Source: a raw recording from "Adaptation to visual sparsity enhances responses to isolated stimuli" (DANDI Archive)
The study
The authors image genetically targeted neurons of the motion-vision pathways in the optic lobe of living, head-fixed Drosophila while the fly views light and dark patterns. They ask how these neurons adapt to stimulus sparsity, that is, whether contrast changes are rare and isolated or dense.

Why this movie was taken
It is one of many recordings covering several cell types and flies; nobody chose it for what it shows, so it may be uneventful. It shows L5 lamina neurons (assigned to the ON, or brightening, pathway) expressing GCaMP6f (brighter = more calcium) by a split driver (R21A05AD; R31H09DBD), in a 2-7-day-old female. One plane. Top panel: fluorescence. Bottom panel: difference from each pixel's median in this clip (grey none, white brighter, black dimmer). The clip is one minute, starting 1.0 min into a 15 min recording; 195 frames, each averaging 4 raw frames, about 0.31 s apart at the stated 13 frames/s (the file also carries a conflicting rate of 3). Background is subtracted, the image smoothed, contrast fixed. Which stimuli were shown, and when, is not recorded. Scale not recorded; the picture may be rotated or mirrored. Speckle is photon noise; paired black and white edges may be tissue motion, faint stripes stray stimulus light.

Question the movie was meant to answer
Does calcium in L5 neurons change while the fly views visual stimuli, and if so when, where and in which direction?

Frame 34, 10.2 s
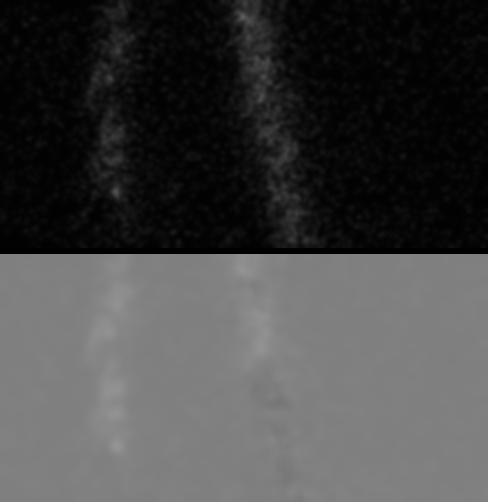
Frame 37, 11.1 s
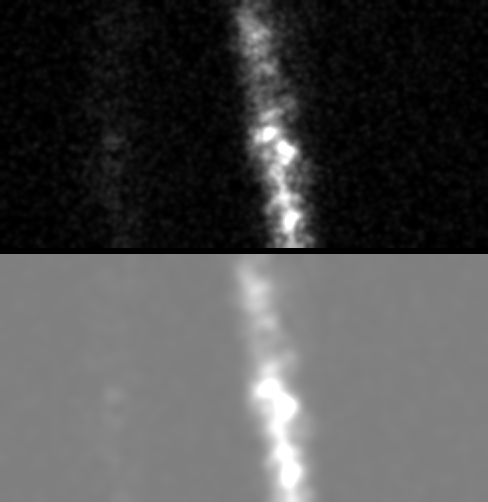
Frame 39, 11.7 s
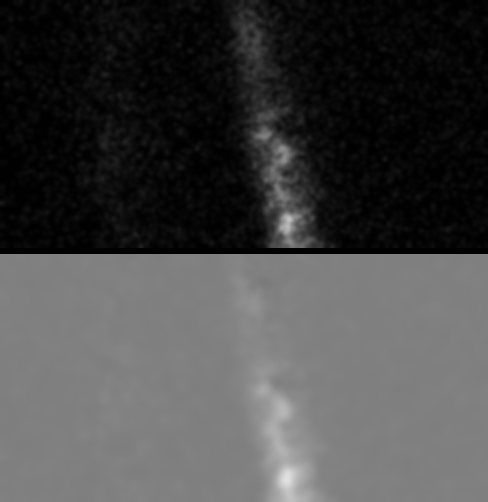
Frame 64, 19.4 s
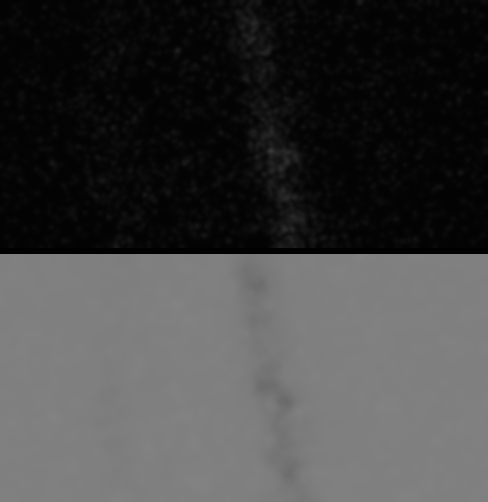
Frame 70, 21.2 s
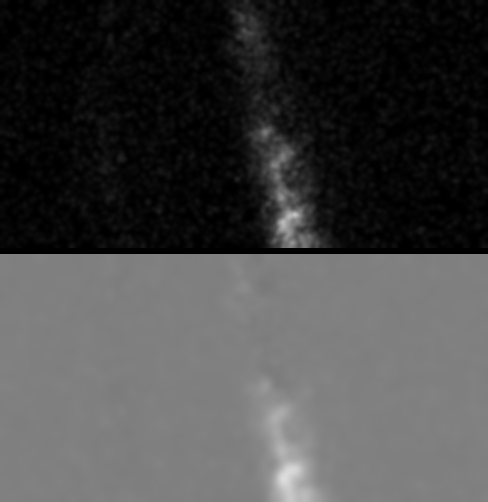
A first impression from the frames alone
Timing between the two arbor strata changes sign between sweeps. Frames: in the first sweep the weak stratum is clearly raised at 10.2 s while the strong one has barely moved, and it has nearly faded by 11.1 s when the strong one glares (lead about 0.5 s in the notes). In the second sweep the strong stratum is already active at 21.2 s with the weak one silent, and the weak one is still raised at 22.8 s (lag about 0.6 s). In the third sweep, which runs in the same direction as the second, the two rise nearly together. Knowledge: strata of one L5 cell share an axon, so a fixed difference in calcium handling should give a lag of constant sign. Inference: the two levels in this plane may belong to different columns with offset views, or the strata may receive separate local inputs and act as semi-independent compartments. The second would be new for L5. Direction alone does not explain the lags, because the second and third sweeps differ. Sampling is 0.31 s, and a depth shift near 10.2 s is possible.

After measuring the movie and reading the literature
Two L5 layers probably see different visual places
In one recording, two layers of the same fly visual cell type light up half a second apart, in opposite order in two opposed sweeps; the likeliest reason is that the imaging plane shows cells viewing different spots in each layer, though single cells could not be followed to prove it.

The decisive test cannot be run: no single L5 cell can be followed between its two arbors in this plane, and there is no stimulus log, receptive-field map or repeat. What follows is about two layers in one fly and four sweeps.

What is seen. L5 cells arborise in two medulla layers, here a weak and a strong stratum. At matched heights the weak one leads by 0.54 s in sweep 1 and trails by 0.57 s in sweep 2, with the same sign in six of six row bins each time; in sweeps 3 and 4 the lag is -0.03 and +0.07 s. The lag is about 1.8 frames. Frame averaging and smoothing treat both strata alike and cannot reverse their order, and no jump in position or width accompanies it. Clipping touches up to 3.9% of bright pixels. The one-minute excerpt limits the count to one repeat per sweep.

What it probably means. Sweeps 1 and 2 travel oppositely along the strata, as do 3 and 4. The reader argued that direction cannot explain the lags because 2 and 3 share a direction, but they share it only as projected on the plane. Half the difference within a pair estimates viewed position, half the sum kinetics. For half-rise these are -0.56 and 0.02 s in pair 1/2, 0.05 and 0.02 s in pair 3/4. A flash-like event and the dense period show no lag. Displaced receptive fields, from a plane cutting columns obliquely, account for this most simply. Axon fragments between the strata are tilted. Tm1 in another fly has similar along-strata slopes and depth slopes that change sign.

What speaks against it. The weak stratum is not a shifted copy. The strong stratum rises to 0.42 of peak before sweep 2 while the weak stays at or below 0.08, and has a local bump at 36.6 s that the weak barely shares. The weak one also decays more slowly, so half-sums from decay are 0.14 and 0.08 s. No in-plane shift aligns both pairs, and depth slopes inside the strong stratum do not match the step between strata. Only one of two pairs carries the large lag. The reversal was not seen in five other movies; two L5 movies lacked clear opposed sweeps, and Mi1 showed no clear depth reversal.

So the timing is real, position is the likely cause (about 85%), and compartments within L5 remain possible (about 8%). The nearest opened paper treats lamina input as retinotopic and aligns receptive fields; the source paper was unavailable. What is left is a caution for comparing layers, not a shown property of L5.

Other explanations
- Semi-independent compartments within an L5 cell with displaced inputs: about 8%. Makes the same prediction for reversal and for zero lag to a flash, and would more naturally allow the strong-only shoulder at 20.6 s and bump at 36.6 s. Untested, since no cell is traced between strata. Receptive-field displacement could also give these if the stimulus first appeared in the view of the strong-stratum cells only.
- A fixed kinetic difference as cause of the sign change: under 2%, as it cannot reverse. A small one coexists (slower weak decay).
- Direction- or polarity-dependent drive of one stratum: about 3%. Peak ratios are constant in 5 of 5 events, but the strong-only shoulder is unexplained.
- Motion or depth shift: under 2%; no calcium-insensitive channel.
- Noise, 4-frame averaging or smoothing: under 1%. Both strata share the same frames; lag is about 1.8 frames with one sign in 6 of 6 bins in each of two sweeps.

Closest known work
Nearest: PMC13211874 (opened, passages). Same: retinotopic lamina input to the medulla is stated; C2/C3 imaged in several medulla layers with similar kinetics to full-field flashes; single-cell receptive fields aligned before averaging. Differs: C2, C3, Mi1, T4/T5, not L5; no lag between strata with moving stimuli. Left as new: only the example of a direction-dependent lag between two L5 strata in one plane, in one movie.
- PMC8371135 (opened, passages): Tm9/Tm4 receptive fields aligned to centres; cites compartmentalised CT1. No L5 strata.
- PMC6797552 (opened, passages): retinotopic columns and chiasm anatomy; no activity.
- PMC7485980 (opened, passages): L2 terminal calcium; mentions L5 contacts in M1 and M5; no L5 timing.
- PMC6823504 (opened, passages): timing of slow-frame imaging; no L5 passage returned.

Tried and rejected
Axial or lateral shift. Fixed lag as cause. Single vertical shift to null both pairs: failed; pair 1/2 would need more than 160 px up, pair 3/4 about 25 px down. Neurite timing between strata: too dim. Early centroid maps had edge artefacts, and a loose mask restores them, so core masks and half-rise are preferred. Tm1 half-sum maps are less flat (SD 0.14 against 0.30 for pair 1/2, 0.08 against 0.18 for pair 3/4). Mi1 fits unstable in several events. Literature searches ran out. First-draft claims withdrawn: half-sum 'at most 0.04 s', clipping of 'single pixels', '5 of 5' as a repeat count, and motion 'within about 2 px'.

